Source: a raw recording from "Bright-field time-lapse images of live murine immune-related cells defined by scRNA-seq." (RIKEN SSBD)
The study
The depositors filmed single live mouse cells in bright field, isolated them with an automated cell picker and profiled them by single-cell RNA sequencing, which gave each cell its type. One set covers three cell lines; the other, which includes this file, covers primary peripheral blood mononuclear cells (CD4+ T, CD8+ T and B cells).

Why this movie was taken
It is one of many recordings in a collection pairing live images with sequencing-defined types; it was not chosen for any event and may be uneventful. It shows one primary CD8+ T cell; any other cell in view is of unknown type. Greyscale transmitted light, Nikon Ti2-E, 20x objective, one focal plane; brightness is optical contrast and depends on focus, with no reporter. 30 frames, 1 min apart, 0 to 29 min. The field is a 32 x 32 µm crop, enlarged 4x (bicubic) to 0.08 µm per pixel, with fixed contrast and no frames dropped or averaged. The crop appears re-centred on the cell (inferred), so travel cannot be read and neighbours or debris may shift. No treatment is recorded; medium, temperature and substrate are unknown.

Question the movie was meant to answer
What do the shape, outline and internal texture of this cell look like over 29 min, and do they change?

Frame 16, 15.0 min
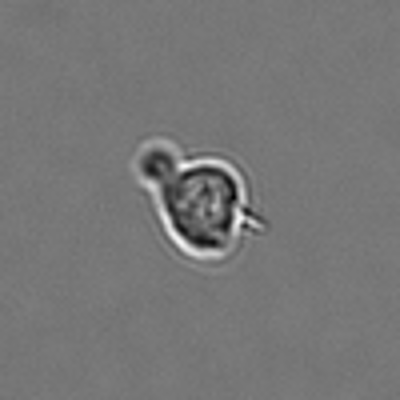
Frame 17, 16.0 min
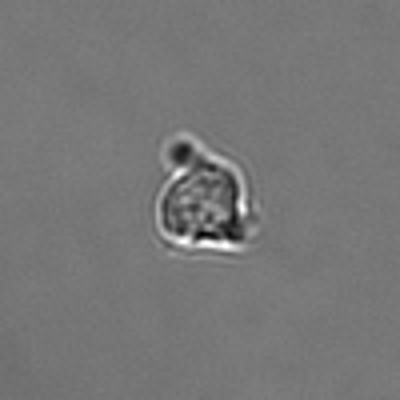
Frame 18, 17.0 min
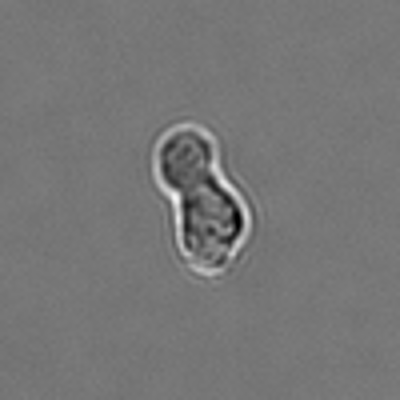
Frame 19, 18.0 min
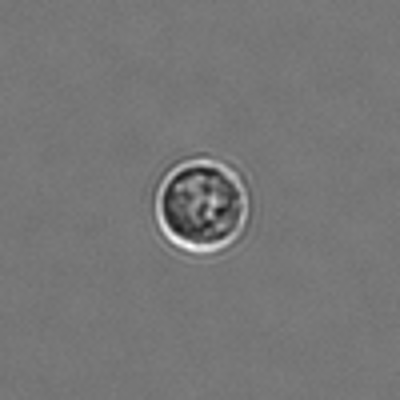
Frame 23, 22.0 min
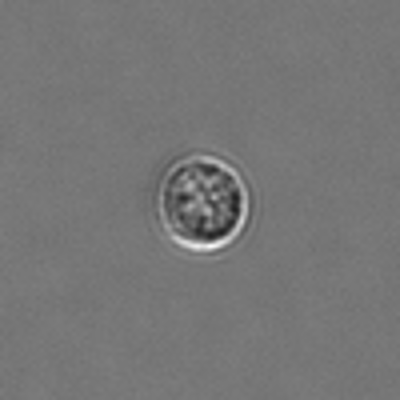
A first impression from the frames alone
Polarity returns in nearly the same orientation after ten minutes without a visible axis. Seen: at 17 min the large lobe trails and the small cap leads. At 28 min the new corner and veil open on the flank facing travel, and at 29 min lobe and fringe again lie along much the same axis. Meanwhile the granules rearranged every frame, which could mean rolling. Inference: if the cell rolled, an internal polarity mark would have been carried round and should not reappear facing the same way, so a cue outside the cell (shear, drift, gradient or substrate) is favoured. If it did not roll, the result fits a hidden internal memory. The rolling question therefore decides which explanation survives.

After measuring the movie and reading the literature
T cell rounds up, then regains its direction
In one movie a mouse killer T cell rounded up for about eleven minutes and, in the single frame that follows, had its lopsided shape back pointing much the same way, but one return could be coincidence, and a steady drift in that direction means a memory inside the cell is not needed to explain it.

What cannot be tested comes first: rotation of the sphere, whether the cell is attached, and whether drift steers it. The return is 1 event in 1 cell, and only one frame follows the sphere.

For 17 min the CD8+ T cell has a lobe at the upper left and a ragged front roughly opposite. By 18 min it is a disc, and it stays nearly circular for eleven frames (aspect ratio 1.02-1.11) before elongating at 29 min. The first reader is right about the shape: the axis is 110° before and 106° after, and the lobe differs by 10-23°. A random lobe comes that close about one time in eight, and 10° is this cell's usual change over 12 min (median 8°, n=5).

The crop follows the cell, but faint background texture recovers its travel, with all 25 testable two-step sums agreeing. The cell moves down and right throughout: 9.05 µm/min polar, 10.25 round, and a never-polar B cell moves at 8.4. So most movement is passive, although sideways speed rises somewhat in the sphere (p=0.03). The mean lobe direction lies within 5-10° of upstream. A direction that persists through the sphere makes hidden memory unnecessary.

Several results weaken the claim that drift sets the lobe. Minute-to-minute agreement between lobe and path has p=0.002 under free permutation but only p=0.059 when time order is kept. The lobe does not predict the next step (p=0.31). Among 3 other CD8 cells, lobe-path agreement is p=0.038, 0.09 and 0.52, and the one that passes turns with its own heading. The background may belong to the optics, making the drift a stage movement; one match between movies of different plates could not settle this.

Nor does direction generally survive rounding: in 3 of 3 one-frame round spells in two other CD8 cells the lobe changed by 82-142°. Those spells are much shorter than this sphere and the lobe call is rough, so they narrow the claim rather than refute it.

The reader's deciding issue, rolling, stays open: texture one minute apart matches no better than unrelated frames, although a synthetic rotation is recovered. Bumps were also visible on other sides of the sphere.

The nearest paper opened describes neutrophil-like cells regaining direction after transient reversal. The record reports nothing on this. I rate an outside direction 42%, coincidence 40%, memory 12%.

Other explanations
1. Coincidence, about 40%. For: 1 event, 13-22% chance, 0 of 3 brief round spells in other CD8 cells return. Against: nothing decisive.

2. Internal polarity memory (centrosome, microtubules, uropod remnant), about 12%. For: the axis returned; directional memory is described in neutrophil-like cells. Against: bumps seen on other sides during the sphere; 0 of 3 brief spells in other CD8 cells preserve direction, though those are one frame long and the lobe call is rough; expected free rotation if unattached (inferred). Not excluded.

3. Stage drift only, with no force on the cell (competes with a physical reading of the drift; lobe direction would then be coincidence or memory). For: the background may belong to the optics; a plate-2 and a plate-8 movie share it (r=0.62 vs control 0.22; offsets agree within 1 px within each cluster). Against: a shared dish would give the same match; the windows never overlap at the same frame number. Unsettled.

4. Active migration with the lobe as uropod. For: lobe lies opposite the step just made here and in plate2_68. Against, for this cell: as a sphere it travels no slower. Better for plate2_68.

5. Processing artefact: see a check (body-centred) and a check (every successive pair shows a non-zero background shift, so no repeated frames). Rejected for the shape return; the fixed crop does hide travel, and one-minute sampling could miss rotation or reopening between frames.

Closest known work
Nearest: PMC8595366 (opened at passages). Neutrophil-like HL60 cells in channels, transiently reversed by light, in one response class regain their original direction, also without a serum gradient; it cites Prentice-Mott 2016 for directional memory after chemoattractant removal and return (searched, not found). Same: old direction recovered after disturbance. Differs: cell line, channels, imposed stimulus, no spontaneous sphere. What is left as new: one spontaneous sphere of about 11 min in a primary CD8+ T cell followed by one return, cause unknown.

PMC6527389 (opened at passages): CD4+ T cells under shear migrate upstream or downstream by ligand; cites Valignat 2014 on wind-vane uropods (not found, a check, not read). Same: an outside flow sets direction. Differs: imposed shear on defined ligands; here flow is not established.

PMC2808253 (opened at passages): microtubules stabilise the T-cell uropod and persistence. Same: uropod loss and re-formation. Differs: drugs; I saw no before/after axis comparison in the passages read.

PMC12148041 (opened at passages): cites swimming of T lymphocytes in suspension; fly fat cells cycle through elongation and rounding. Differs: other cell; no axis-return test in the passages read. PMC7499394 (Aoun 2020) was not available.

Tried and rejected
Travel from crop position: impossible, replaced by background registration. Rolling from granule texture: no signal above null although the control works. Stage drift versus substrate by matching mosaics: one plate2/plate8 match, unsettled. Shared jitter between movies: same-plate pairs -0.12 to 0.25, cross-plate pairs -0.40 to 0.12, none convincing. Neighbour in plate2_68: that step was lost (r 0.3). Free-permutation p=0.002 for lobe versus step does not survive the time-order-preserving test at 0.05 (p=0.059). Automatic lobe direction confuses front and tail in plate8_88 and the B cell.

